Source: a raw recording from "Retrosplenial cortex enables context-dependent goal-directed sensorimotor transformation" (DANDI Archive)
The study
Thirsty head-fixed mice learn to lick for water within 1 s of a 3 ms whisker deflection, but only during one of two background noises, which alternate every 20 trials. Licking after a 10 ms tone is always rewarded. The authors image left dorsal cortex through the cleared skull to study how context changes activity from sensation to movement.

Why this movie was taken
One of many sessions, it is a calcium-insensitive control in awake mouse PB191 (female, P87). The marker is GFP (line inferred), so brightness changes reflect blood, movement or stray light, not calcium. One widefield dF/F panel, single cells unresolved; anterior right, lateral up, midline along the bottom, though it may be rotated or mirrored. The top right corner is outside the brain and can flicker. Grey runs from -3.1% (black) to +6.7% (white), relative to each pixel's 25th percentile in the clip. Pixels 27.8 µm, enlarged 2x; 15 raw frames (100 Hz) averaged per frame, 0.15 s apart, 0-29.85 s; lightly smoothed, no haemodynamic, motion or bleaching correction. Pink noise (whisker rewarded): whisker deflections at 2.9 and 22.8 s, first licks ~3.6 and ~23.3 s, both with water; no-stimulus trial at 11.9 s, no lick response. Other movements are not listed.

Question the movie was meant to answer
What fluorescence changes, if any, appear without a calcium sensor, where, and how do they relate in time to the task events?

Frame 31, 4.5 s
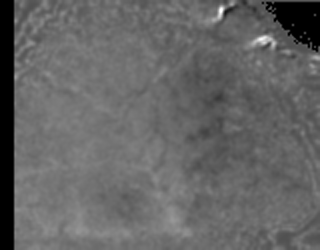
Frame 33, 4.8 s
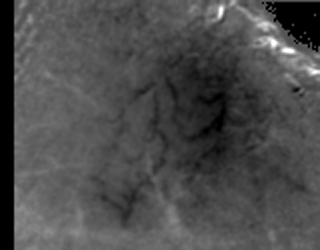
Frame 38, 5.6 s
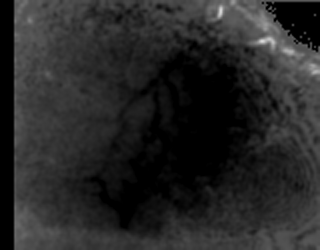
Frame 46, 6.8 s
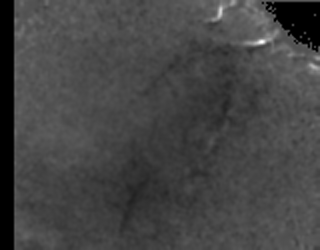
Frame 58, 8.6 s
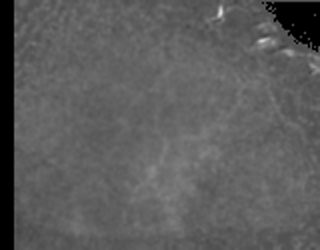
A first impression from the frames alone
A second venous brightening accompanies the onset of arteriolar darkening in all three sequences. Seen: after the first brightening the trunk dims (4.5, 17.4-17.6, 24.6 s) and then brightens again (4.7, 17.9, 24.8-24.9 s), close to when dark arteriolar branches appear (4.8, 18.1, 24.8 s). Established: the skull is nearly rigid, so added arterial blood must displace other fluid, and thin-walled veins are compressible. Inference: dilating arterioles may squeeze the veins, or a second body movement may empty them. The border streaks flare at the same times, and at 17.9 s the veins brighten before branches are sharp, so movement remains a strong rival.

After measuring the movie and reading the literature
Vein pales again as movement and dilation coincide
In three of three bouts in one mouse, a large brain-surface vein paled, recovered and stood out pale again about when nearby arteries widened, but the mouse's head or tissue was also moving then and in one bout much of the effect was darkening around the vein, so no squeezing by arteries is shown.

Missing tests first: body movement, vein diameter and pressure were not measured, raw fluorescence for registration was not available, and no dilation free of movement was large enough to test squeezing well. Cause is therefore untested.

The marker does not report calcium, so a paler vein most likely means less blood in the light path. In three of three bouts in this one mouse, the medial trunk pales at movement onset, recovers, and stands out again near the start of arteriolar darkening. Trunk contrast rises from 0.69 to 1.63, 0.97 to 2.04 and 1.21 to 2.29 per cent, against a quiet sd of 0.15. The trunk's own brightness rises in all three, for one frame only in sequence 1. Over the whole venous mask brightness rises in two of three; in sequence 1 it does not, and the contrast comes from darkening surroundings. So the claim of venous brightening holds firmly for sequences 2 and 3 only.

Movement overlaps the rise in three of three (border z above 4). In two of three a border pattern from first movement onset returns. But sequence 1's highest value falls in a still frame, a border-motion model underpredicts all three peaks, and some trunk rises elsewhere came with little motion. Arteriolar darkening precedes the trunk in sequences 1 and 3 but not in sequence 2.

Other GFP movies do not settle it. Of 16 large vein steps in four movies, 9 came with movement only, 6 with movement and dilation, none with dilation only, one with neither. Only 20 frames had dilation alone, and the test missed the three second peaks, so this is weak. PB192's vein pales with movement and unchanged arterioles, and also once as dilation begins with movement. PB194's 28 s rise starts before arteriolar darkening and continues into it with movement present. A hump in PB191's second session is only contrast.

Could processing make it? The 25th-percentile subtraction is constant per pixel and cannot create timing. Averaging 15 frames hides order below 0.15 s. Vessel-minus-surround measures do create a false rise when surroundings darken, as in sequence 1. In sequence 1 the surroundings approach black clipping after about 5.1 s, so the fade there is unreliable. White clipping affects first peaks only. Three bouts come from one 30 s excerpt.

I favour a repeated movement or posture release, by inference, at about 55 per cent. Early blood loss from draining veins at locomotion onset is published (PMC11931294, opened). What remains is a second rise near arteriolar onset, an unseparated variant in one mouse. The passages of the source paper that I read do not discuss it.

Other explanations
1) Dilation squeezes veins (about 20% as main cause; it may add). For: darkening precedes the trunk rise in sequences 1 and 3; in PB194 the vein rises 1.12 to 2.00 at 28.50-28.80 s as arterioles darken, after the main jump. Against: that stretch still has z 2.7-8.6; the rise began at 27.9-28.2 s, before darkening; in sequence 2 the trunk does not lag; contrast falls at 18.6-18.75 s during continuing darkening; 0 of 20 dilation-only frames have a step rise, weakly. 
2) Contrast only: surroundings darken around an unchanged vein (about 15% overall; likely the main part of sequence 1 and the 18.45 s rise). For: a check absolute traces. Against: trunk absolute rises in 3 of 3, strongly in 2. 
3) Focus or height change lowering vein contrast (about 10%). For: movement coincides, ridge symmetric. Against: mainly one tree responds. 
4) Noise: unlikely for the trunk, rises well above 0.15 sd.

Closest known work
PMC11931294 (opened, passages read): in awake mice locomotion gives an early haemoglobin fall in draining and meningeal veins before the arterial rise; pressure compression or 'space-saving' is proposed; they note others saw sharp vein constrictions at multiple time points. Same: draining vein loses blood with movement around arterial dilation. What is left as new: a recovery and second rise near arteriolar onset, in one mouse and three bouts, with cause unseparated. PMC12119086 (opened, passages read): GFP brightness changes at locomotion onset from blood; no venous double peak in passages read. PMC4181491 (not opened, search text only): most dural vessels constrict during locomotion. Searches in checks gave no closer match.

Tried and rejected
Withdrawn after the check in a check: the PB191 second-session hump as support for squeezing (absolute brightness falls); PB194's 5 s dilation as 'quiet' (z 9.8 at 4.95 s); PB194's 28 s event as having little further motion (z up to 17); PB192 as having no rise near dilation onset. Also rejected: fixed-offset PB194 trace, whose offset hit the search limit; diffuse masks of; flank-subtracted sinus hump, confounded by flank darkening; within-event correlations on 8-11 frames, in which both a border component and arteriolar contrast correlate with trunk change. Global registration not possible.

